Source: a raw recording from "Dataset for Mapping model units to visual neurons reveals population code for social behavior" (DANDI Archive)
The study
The authors ask how lobula columnar (LC) visual neuron types, which link the optic lobe to the central brain, together encode the sight of a female and guide male courtship in Drosophila. They silence LC types during courtship, model the behaviour with a neural network and image calcium in five types (LC6, LC11, LC12, LC15, LC17).

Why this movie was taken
It is one of many recordings made to measure LC responses to visual stimuli. A head-fixed male, 4-7 days old, stood on an air-supported ball; a screen on his right showed moving spots and an animated female changing size, position and rotation. The tissue is a right-hemisphere optic glomerulus, the massed axon terminals of one LC type (not named in the file). Left: GCaMP6f fluorescence, brighter with calcium, single-plane two-photon. Right: smoothed rise above each pixel's 25th percentile in this clip, black 0 to white 78 raw units. The excerpt is 59.7 s of a longer session, 200 frames about 0.3 s apart, each averaging 15 raw frames; 0 s is the clip's start. Stimulus times and scale are not recorded. Sideways motion was corrected; depth motion and bleaching were not. Speckle is photon noise.

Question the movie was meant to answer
Does calcium in the terminals change during the session, and if so when, where and by how much?

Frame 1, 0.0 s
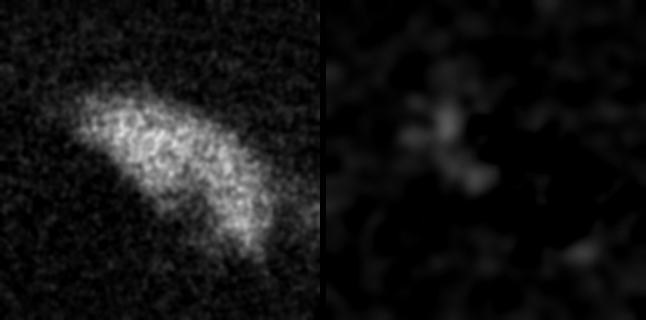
The bright curved body is an optic glomerulus, where the axon terminals of one LC type are packed together. In work on these neurons, each cell's dendrites sample a small patch of the visual field in the lobula, and its axon joins its siblings here to synapse onto central-brain neurons. Most types seem largely to give up the retinotopic map at this point, so the summed activity reports what feature is present more than where it is. Depolarised terminals admit calcium through voltage-gated channels, which drives transmitter release. GCaMP6f binds that calcium and brightens, so it reports presynaptic activity, smoothed over several hundred milliseconds. The experiment asks how this population answers moving spots and a female-like figure.

For now the terminals appear close to their low level for this clip. GCaMP6f outlines the whole glomerulus, but resting indicator and the amount of membrane contribute to that brightness, so it does not show firing. The rise map is nearly black along the narrower arm, with only weak patches in the broader part and one near the arm's tip. These could be slight residual activity in a few terminals, but photon noise or a small depth shift would look similar, so a single frame cannot establish a response.

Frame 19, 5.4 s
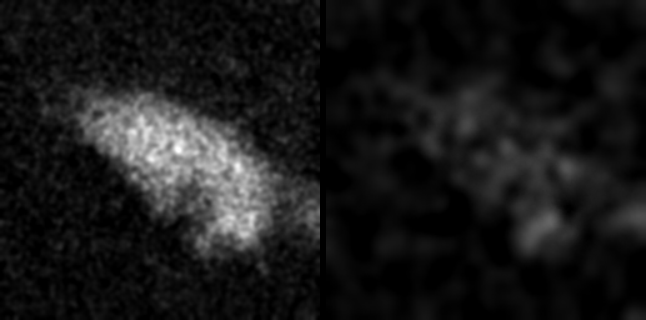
The terminals stay near their low level for most of this interval, with no glomerulus-wide calcium rise. A weak elevation in the broader part recurs in roughly the same place until about 4.5 s, which makes pure photon noise a less likely explanation than I allowed earlier. It could be slight sustained calcium in some terminals, or a plane sitting at a slightly different depth from the one that set the baseline.

By 5.4 s that patch has faded and the signal has moved to the inner side of the narrow arm's end, with a faint rise through the middle and another in tissue beside the glomerulus. Calcium entry could brighten a subset of terminals this way, but it should not reshape the neuropil. Here the arm's end also looks broader and hooked inward, so the brain probably shifted in depth, perhaps as the fly moved, bringing different terminals into the plane. A response to the stimulus is not established.

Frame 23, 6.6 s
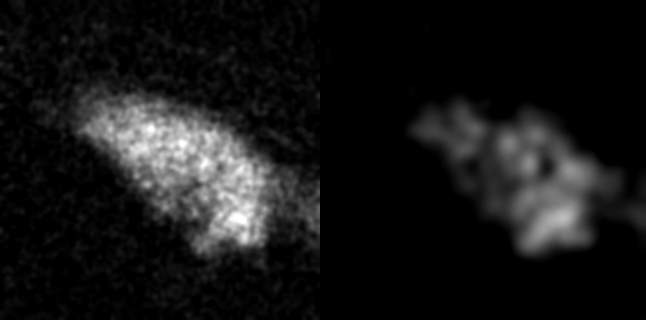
The LC terminals now appear to be taking up calcium as a population. By 6.6 s GCaMP6f is elevated across most of the glomerulus, the broad part included, and the last 0.3 s brings by far the largest shared step. The arm's end stays highest, at over half the display range.

The growth before that step looks different. From 5.4 to 6.3 s the arm's end and its inner hook brighten while the far end of the broad part fades, which a change of depth would do and shared calcium entry would not. That part of the climb, the 5.4 s patch included, was probably mostly displacement, which may still exaggerate the arm's end.

The dark surroundings drop abruptly at 6.0 s, just before the shared rise, and are about 6 raw units below their earlier level by 6.6 s. Less screen light reaching the detector could do this evenly across the field, though that is a guess; the true calcium rise would then be slightly larger than shown. Probably, visual drive is depolarising many LC cells and opening their presynaptic calcium channels. Without stimulus times, the trigger remains unknown.

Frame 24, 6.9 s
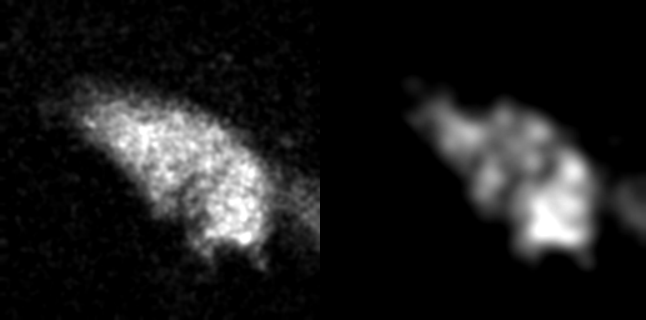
The LC terminals are still gaining calcium, and the gain is uneven. In 0.3 s the rise at the arm's end goes past the map's ceiling, to roughly 90 raw units in its brightest part. Terminals along the arm's outer side follow close behind. Patches of the broad part reach half range or more, including its inner margin, which was almost silent at 6.6 s, while terminals in the middle gain less. Averaged over the whole glomerulus, GCaMP6f is now nearly 40% above its usual level.

Continued presynaptic calcium entry, summed by GCaMP6f, could produce so fast a climb across the population, probably under sustained visual drive. Some depth movement is probably mixed in: a thin spur reappears at the arm's tip, which calcium would not create. Tissue beside the glomerulus brightens too. But the rise reaches the broad part, its inner margin and the arm together, so displacement can account for little of it; the arm-end peak is the least secure part. The dark surroundings have dimmed further, by about 8 raw units in all, so no added light is lifting the terminals.

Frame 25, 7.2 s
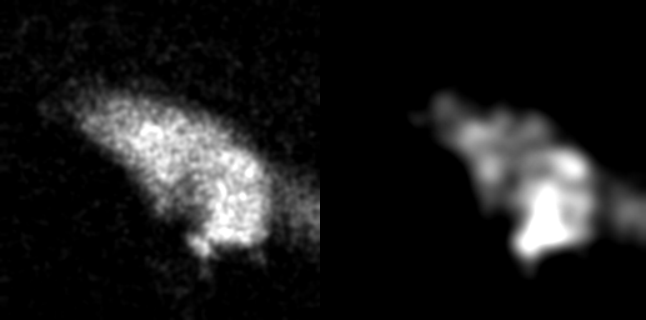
The LC population has stopped climbing together: terminals in the broad part hold near half the display range, its inner margin slips back a little, and some along the outer edge of the middle dim. Calcium entry there may now be roughly balanced by buffering and extrusion, though GCaMP6f lags calcium and one 0.3 s step cannot separate a plateau from a brief pause.

Only the arm keeps changing, and unevenly. Its ceiling-level zone spreads up the centre and into the inner hook, and a patch on the outer side reaches near ceiling, while the outer corner of the end falls back. Some terminals could be gaining drive as others lose it, but the end's outline changes as well: the inner prong brightens and the outer one nearly vanishes. Different terminals have therefore probably entered the plane, and adjacent tissue brightens again. I read the elevated broad part as activity that persists, and the arm-end redistribution as largely movement.

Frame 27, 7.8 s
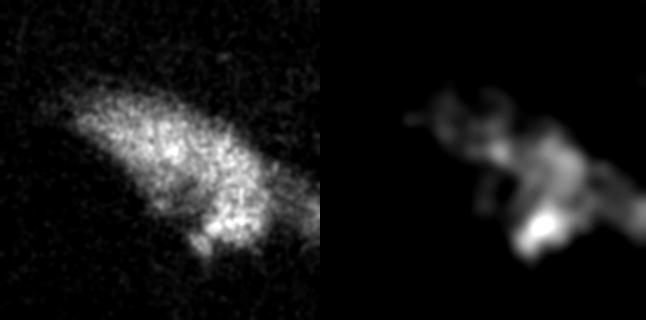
The LC terminals are now losing calcium as a population, so the rise that began near 6 s looks like a transient of about 1.5 s. The loss is slow and patchy at first: by 7.5 s the outer edge of the broad part has dimmed, while its inner side and most of the arm remain high. Between 7.5 and 7.8 s nearly the whole glomerulus falls. The broad part drops well below half range apart from one small patch, its inner margin is almost silent, and only a small core at the arm's end stays at the ceiling.

Probably drive to the LC cells has weakened, their calcium channels are closing, and buffering and extrusion are clearing the terminals; GCaMP6f can decay this fast. The neighbouring tissue does not fall, so this is not general dimming. The hooked end persists, so part of its remaining signal may be displacement. The persistence I inferred at 7.2 s was brief.

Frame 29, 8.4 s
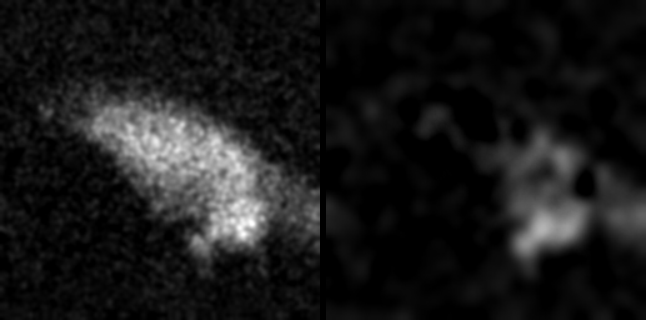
The LC terminals have largely cleared the calcium from this transient. Most of the fall comes by 8.1 s: the broad part returns close to its low level, and the arm's end drops from the ceiling to about 70% of the display range. Drive has probably ended, leaving buffering, extrusion and GCaMP6f unbinding to finish the decay.

The arm's end then barely falls by 8.4 s, while its residual signal spreads to the outer corner and the outer patch higher up dims. Some terminals there may clear calcium more slowly, but the hooked outline persists and a gap opens beside the neighbouring tissue, so displacement probably contributes.

The surroundings jump back by about 7 raw units at 8.1 s, to the level they held before 6.0 s. The dimming therefore lasted about 2 s and bracketed the transient. A darker screen, leaking less light into the detector, could do this, perhaps as the stimulus came and went; that is only a guess. The returning light would make the true calcium fall slightly larger than it appears.

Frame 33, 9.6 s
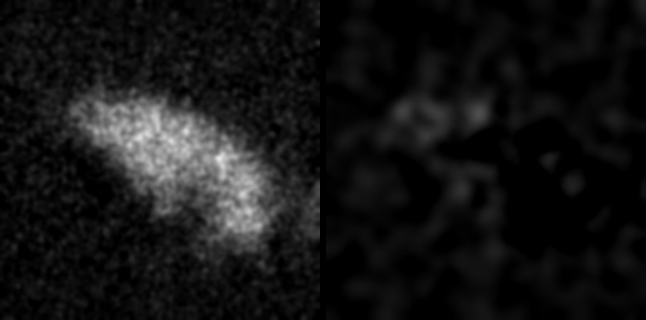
The LC terminals are back near their low level across the whole glomerulus, and the last part of the return probably owes more to the brain moving than to calcium clearance. The inner part of the arm's end stays at roughly two thirds of the display range through 9.0 s while its outer corner fades. It weakens by 9.3 s and is almost gone at 9.6 s. The inner prong and the rise in the neighbouring tissue disappear at the same step, and the broad part regains its earlier outline.

Clearance would dim terminals without removing a prong or silencing adjacent tissue, so the plane has probably returned to its earlier depth. That weakens the slow-clearance idea from 8.4 s, and supports displacement as the source of the similar patch at 5.4 s. Weak patches also reappear in the broad part, so the early elevation there may belong to this plane. The shared rise and fall from 6.6 to 8.1 s remains the best evidence of activity.

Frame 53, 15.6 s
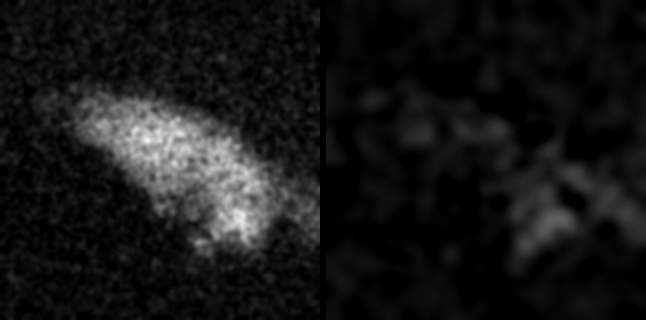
The LC terminals show no second population-wide calcium rise in these six seconds. Drive to the LC cells probably stays weak, or else produces too little presynaptic calcium for GCaMP6f to resolve here.

Instead, a weak signal alternates between the two ends of the glomerulus. At 10.5 and 12.6 s the broad part is slightly elevated while the arm is almost silent and a thin spur extends from its tip. At 11.7 s the faint signal is spread more evenly. By 14.7 s some signal has returned to the arm, and at 15.6 s its end reaches about a third of the display range, with the inner prong back, the spur gone and neighbouring tissue brighter.

Terminals do not gain or lose spurs and prongs in a second, so the brain is probably moving back and forth in depth. The 15.6 s pattern resembles that at 5.4 s, again without a glomerulus-wide rise, which supports displacement as the main source of both. A small local calcium rise at the arm's end remains possible.

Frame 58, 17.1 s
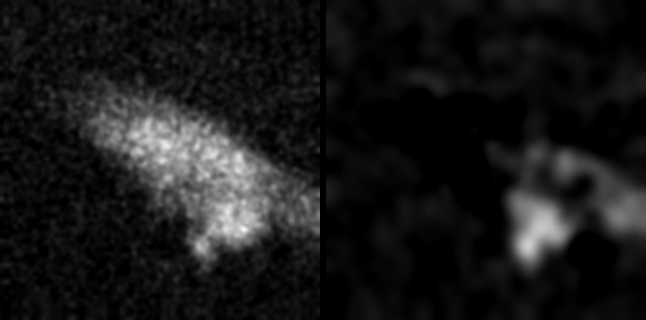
The LC terminals still show no shared calcium rise; the plane is probably drifting further through the glomerulus, with the arm's end entering it as the broad part leaves. The rise at the arm's end climbs from about a third to about 80% of the display range in 1.5 s, pausing a little over half before its last two steps, and its peak moves from the core into the inner prong. The neighbouring labelled tissue brightens too, mostly after 16.5 s. Meanwhile the broad part falls to or below its baseline and its far end fades and tapers.

A common visual drive should not remove part of the neuropil while brightening tissue outside it. Local calcium entry at the arm's end could add to the signal, but nothing here requires it. Displacement alone can therefore probably lift the arm's end by about 60 raw units, half of what its brightest part reached at 7.2 s, where the map's ceiling hid the difference. The broad part's rise is still the safer measure of activity.

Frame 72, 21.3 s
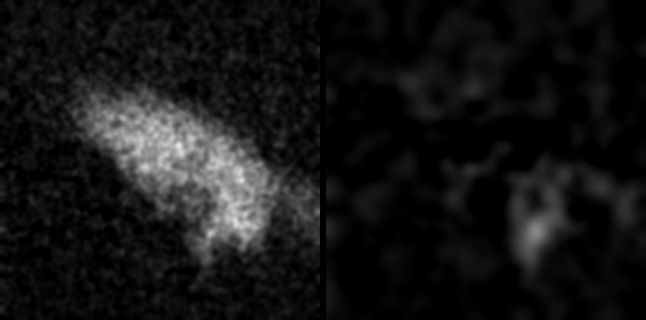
The LC terminals still show no shared calcium rise, and the brain probably keeps shifting back and forth in depth rather than drifting steadily one way, as I suggested at 17.1 s. The arm-end signal falls from about 80% of the display range to about half by 18.6–18.9 s, climbs to about 90% at 19.5 s, its highest since the transient, then declines to about half by 21.3 s. The neighbouring tissue weakens, recovers and fades with it, while most of the broad part stays at or below baseline. Shared displacement explains this most simply, although calcium could also covary if that tissue carries neurites of the same LC cells.

By 21.3 s the broad part's far end is fuller, a cleft separates it from the arm, and the arm's end is notched. This recalls the outline at 6.9 s, but the broad part now shows only faint patches. That supports its rise then as calcium entry rather than displacement alone.

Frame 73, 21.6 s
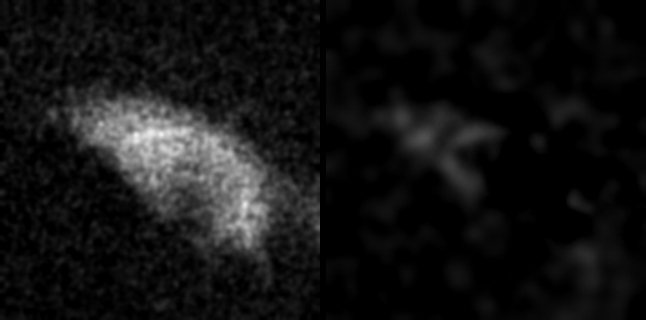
The LC terminals give no sign of a new population response; the brain has probably jumped back in depth to the plane seen at 10.5 and 12.6 s. In one 0.3 s step the arm-end signal goes from about half the display range to almost nothing, the inner prong disappears, the thin spur returns at the arm's tip, and the rise in the neighbouring tissue largely goes. GCaMP6f can lose much of its signal that fast, but calcium clearance would not swap a prong for a spur. The similar abrupt step at 9.6 s fits the same explanation, perhaps driven by the fly moving.

Terminals in the broad part meanwhile rise to about a third of the display range, in separate patches and streaks. This plane has shown a weak elevation there before, so different terminals coming into view probably account for it. A little calcium entry could add to it, but the arm does not share the rise.

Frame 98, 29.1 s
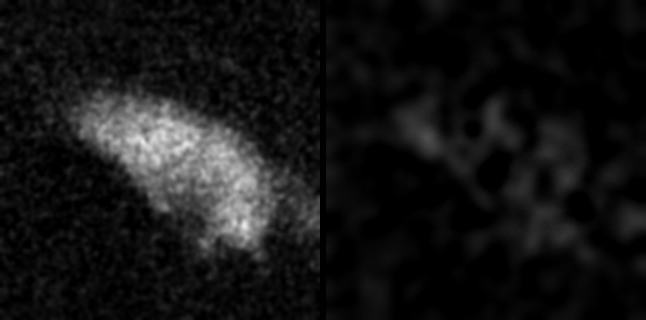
The LC terminals stay near their low level for these 7.5 s, with no shared calcium rise. Either the stimulus now drives these cells weakly, or the calcium entry is too small for GCaMP6f to resolve; without stimulus times, adaptation cannot be told from a stimulus these cells do not prefer.

The weak signal instead keeps changing ends, seldom exceeding about a third of the display range. At 22.8 s it sits mostly in the arm and neighbouring tissue, with the inner prong back. By 24.0 s the broad part carries it, the arm is nearly silent and the spur has returned. At 25.8 s one patch in the broad part briefly reaches about half of range with the arm silent again. Later the patches are fainter and mixed, and at 29.1 s they are spread thinly over both ends beside a notched arm tip. The outline changes with the signal, so the brain is probably still moving in depth, over a smaller range than at 15–21 s.

Even at 25.8 s the broad part as a whole is only a few percent above its usual level, against roughly a quarter at 6.9 s, which strengthens that earlier rise as activity.

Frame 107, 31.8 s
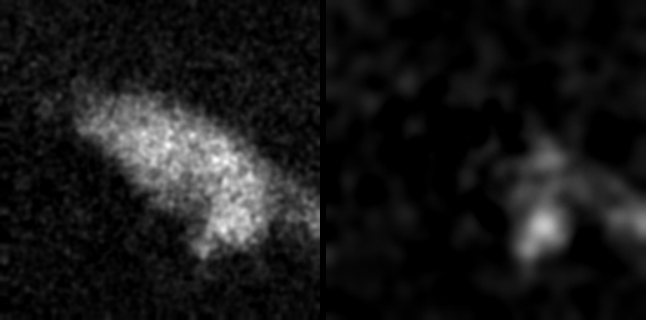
The LC terminals still show no shared calcium rise; the plane has probably returned toward the depth seen near 17 s, so the movement is no longer confined to the small range I described at 29.1 s. The arm-end signal builds unsteadily: it nears half the display range at 30.6 s, slips to about a third by 31.2 s, then jumps to roughly three quarters by 31.8 s. The inner prong is then prominent, the outer notch has gone and the neighbouring tissue is bright again, while the broad part lies at or below its baseline. Drive common to the population should have raised the broad part too, as it did near 7 s.

The match is imperfect: at 29.4 s the arm's end brightens with little change in the neighbouring tissue, and at 30.0 s that tissue rises more than the arm. A little local calcium entry could therefore be superimposed, but steps this small are close to the frame-to-frame flicker.

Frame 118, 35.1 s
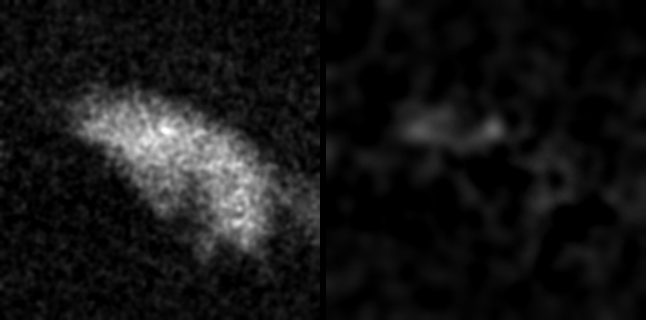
The LC terminals show no shared calcium rise here either; the brain probably stayed displaced in depth until about 34.5 s, then moved back. The arm-end signal wavers between roughly 40% and 70% of the display range, lowest at 33.0 s, without a sustained trend. Between 34.5 and 35.1 s it drops to almost nothing, the rise in the neighbouring tissue goes with it, and the inner prong shrinks to a faint nub. The broad part regains its bulging inner side, with a cleft separating it from the arm. Calcium clearance could dim the terminals but could not reshape the neuropil.

Two patches in the broad part reach about a third of range at 35.1 s, no more than at 21.6 s, so newly exposed terminals can account for them.

Abrupt losses of arm-end signal also ended displacements at 9.6 and 21.6 s. The fly's own movements, perhaps muscle contractions in the head, could release the brain this way, but that is a guess.

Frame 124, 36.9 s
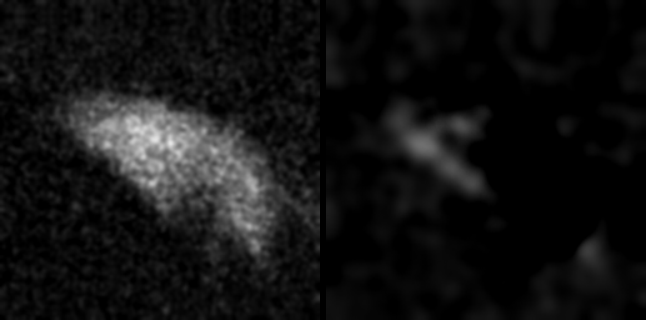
The LC terminals show no shared calcium rise; the brain has probably moved past its usual depth, in the direction opposite to the arm-end displacements. Until about 36.0 s only shifting patches near flicker level appear. The inner nub then fades as the spur persists at the arm's tip, and a patch in the broad part consolidates by 36.3–36.6 s. The largest step comes at 36.9 s: the arm narrows to a taper, its rise falls to zero except at the displaced tip, and the neighbouring labelled tissue nearly vanishes.

A streak of terminals along the broad part's inner side meanwhile reaches a little under half the display range. Local calcium entry could contribute, but the narrowed arm makes newly exposed terminals the simpler source.

This differs from the 7 s event in size as well as in spread. The broad part as a whole barely changes, and total fluorescence of the glomerulus falls by about 16%, whereas near 7 s it rose by nearly 40%. Movement of this kind redistributes or removes signal; it does not add it everywhere.

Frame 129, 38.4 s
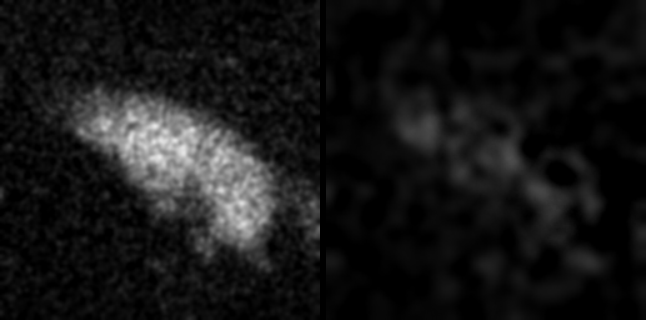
The LC terminals show no shared calcium rise; the brain probably held its overshoot for about half a second, then eased back to its usual depth. At 37.2 s the arm is still tapered and dim, its rise is zero except at the displaced tip, and the neighbouring labelled tissue is missing. The patch in the broad part peaks at about half the display range, then breaks up by 37.5 s. From 37.5 to 38.4 s the arm widens and brightens, the tip signal fades, the inner nub returns faintly and the neighbouring tissue reappears.

The arm's brightening could pass for calcium entry, but it mostly climbs from below baseline back to it, ending with only thin patches over both ends. Its widening also fits a returning plane. The broad part's patch is narrow and smaller than its brightest patches near 7 s, its mean is slightly below normal, and the whole glomerulus is about 22% dimmer than usual at 37.2 s. Both size and spread therefore still separate the 7 s event from movement.

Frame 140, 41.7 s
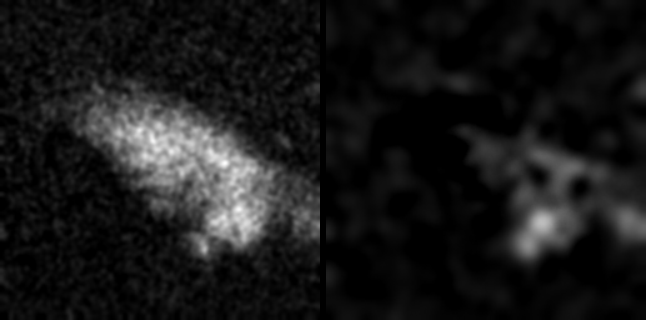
The LC terminals show no shared calcium rise; the brain probably stayed near its usual depth until about 41.1 s, then swung toward the arm-end side. From 39.0 to 40.2 s the broad part carries weak patches, up to about a third of the display range, while the arm is nearly silent and the spur marks its tip. At 40.5 s the inner nub and a faint arm-end signal appear, then fade by 41.1 s, perhaps a small displacement that reversed.

By 41.7 s the arm's end reaches roughly three quarters of range, the inner prong is bright, the spur has gone and the neighbouring tissue has risen, while the broad part falls to or below baseline. Local calcium entry could add to the arm's end, but would not reshape it. The pattern closely repeats 17 and 31.8 s: displacement lifts one end while lowering the other, unlike the rise of both near 7 s.

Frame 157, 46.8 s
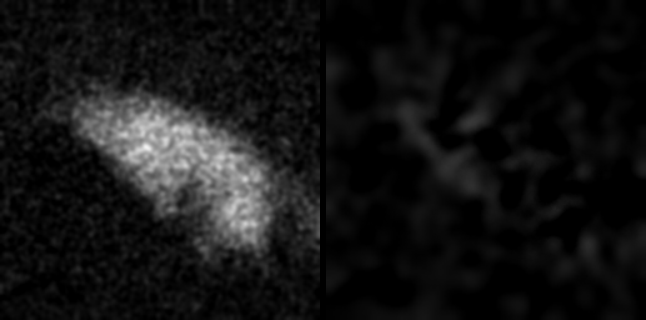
The LC terminals show no shared calcium rise; the brain probably held its arm-end displacement for about four more seconds, then returned to its usual depth. Until 45.9 s the arm's end wavers between roughly 40% and 80% of the display range without a trend, the inner prong stays bright, and most of the broad part lies at or below baseline. Between 45.9 and 46.8 s that signal falls to almost nothing, the prong fades to a faint nub, and a cleft reopens between arm and broad part. Clearance could dim GCaMP6f this fast, but could not restore the outline. The broad part gains only a weak streak along its inner side.

The neighbouring tissue flickers but holds its level until about 46.2 s, then falls together with the arm's end and the prong. One shared movement explains all three, with no need for local calcium entry to sustain the arm's end. As at 31.8–35.1 s, the displacement is held and then released quickly, perhaps reflecting a posture the fly maintains, though that is a guess.

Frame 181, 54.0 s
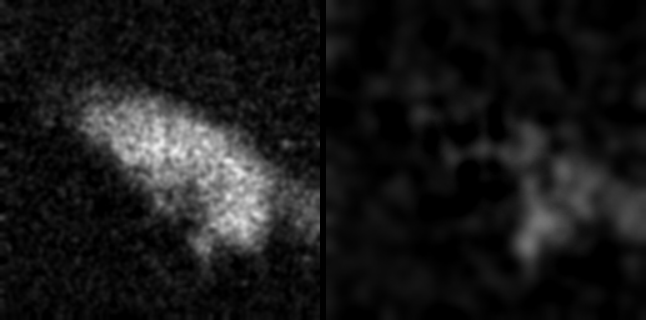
The LC terminals show no clear shared calcium rise; the brain probably keeps rocking in depth, now swinging to both sides of its usual position. At 48.0 s the arm's end is weakly elevated with the inner prong back, and by 50.4 s the faint signal lies mostly in the broad part. At 52.8 s the arm thins into a long spur and its rise falls to zero except near the tip, while the broad part carries a patch at about a third of the display range, a milder version of the 36.9 s overshoot. By 54.0 s this has reversed: the prong and neighbouring tissue brighten, the arm's end nears half range, and most of the broad part returns to or below baseline.

From about 48.6 to 49.2 s, and again near 51–52 s, both ends carry weak patches together, at about a quarter to a third of range. Weak shared calcium entry is possible, but the gain is no more than about 5% even at 49.2 s and close to flicker, so it does not match the 7 s transient.

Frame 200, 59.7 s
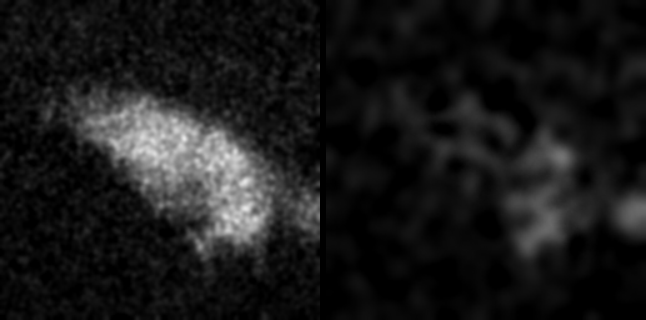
The LC terminals end the clip without a second shared calcium rise; the brain probably swung further toward the arm-end side and had begun to ease back by 59.7 s. The arm-end signal climbs from about half the display range to roughly three quarters at 55.8 s, slips to about 40% at 57.6 s, recovers to around 70% by 58.8 s, then drops again to about 40%. The inner prong persists throughout, and the broad part stays near or below baseline, gaining only faint patches by the end. That is the held displacement seen at 31.8 and 41.7 s, not drive common to the population.

Terminals along the arm's outer side also brighten, most clearly at 57.0 s, and the neighbouring tissue is up in the last frame as the arm's end falls. Differences this brief are close to flicker, so a little local calcium entry is possible but not needed.

Across the clip, only the rise from about 6.6 to 8.1 s involved both ends strongly, making it the one probable population response. It lifted the glomerulus by nearly 40%, about a third once movement is allowed for; its trigger is unknown.

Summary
LC neurons gather visual features in the lobula and send axons to one optic glomerulus, where calcium entering the terminals drives transmitter release onto central-brain neurons. GCaMP6f reports that calcium as a slightly delayed, smoothed signal.

The terminals began near their low level, with weak patches in the broad part. From about 5.1 to 6.3 s a depth shift probably brightened the arm's end. Between about 6.3 and 6.9 s calcium probably rose across much of the population, most strongly along the arm. It levelled off near 7.2 s, fell sharply by 7.8 s and had largely cleared by 8.4 s.

No comparable shared rise followed. Instead the brain probably rocked in depth. Displacements lasting seconds brightened the arm's end and exposed an inner prong, notably at 15–21, 31–35, 41–46 and 54–59 s, while the broad part stayed low. Opposite overshoots, clearest at 36.9–37.2 s, tapered the arm and brightened only a patch of the broad part, while the glomerulus as a whole dimmed. These changes in outline cannot come from calcium.

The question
The movie largely answers this. Calcium probably changed once, rising clearly at 6.6 s, highest at 6.9–7.5 s and nearly gone by 8.4 s. Average fluorescence of the glomerulus rose nearly 40%: about a quarter in the broad part (roughly 30 raw units) and about 55–60% in the outer arm and arm's end, where the brightest part reached about 120 raw units, beyond the rise map's 78-unit ceiling. Allowing for depth movement leaves a shared rise of about a third. No other moment exceeds about 7%, near the noise. Displacement lifted the arm's end by up to about 70 raw units (19.5 s), so size there alone is poor evidence; the broad part is the safer measure, since movement left its average almost unchanged. The arm's share of the rise is less certain. Smaller local responses cannot be excluded, and without stimulus times the trigger is unknown.

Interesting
1. The dark surroundings fell evenly and abruptly at 6.0 s, kept falling to about 10 raw units below normal at 7.5 s, and jumped back at 8.1 s, the only such dip in the clip. It began just before the shared rise. Less screen light leaking into the detector would explain it, perhaps a dark object growing on the screen, so the stimulus may have driven the transient. Similar dips lasting about 1–2 s occur in other recordings of this dataset, some with a response and some without, and many responses come without a dip. Confidence is moderate that the screen changed and lower that this was the trigger; stimulus logs, a photodiode and repeated trials would test it.

2. The brain held displaced positions for seconds, then often returned within about a second. The fly may be holding a posture or contracting head muscles, so apparent activity could correlate with behaviour. Real activity could too: in other work, walking suppresses small-object glomeruli but not looming-sensitive ones [PMC9651947]. I am fairly confident of the movement, but not its cause. Volumetric imaging with a calcium-insensitive red marker and video of the fly would test both.

3. The arm's end and the neighbouring labelled tissue brightened and dimmed together through nearly the whole clip outside the transient (correlation about 0.9), departing only for single frames, as at 59.7 s. One shared depth movement explains this best, though that tissue could also be neurites of the same LC cells. Confidence in the shared movement is moderate; single-cell labelling and depth-corrected imaging would distinguish these.

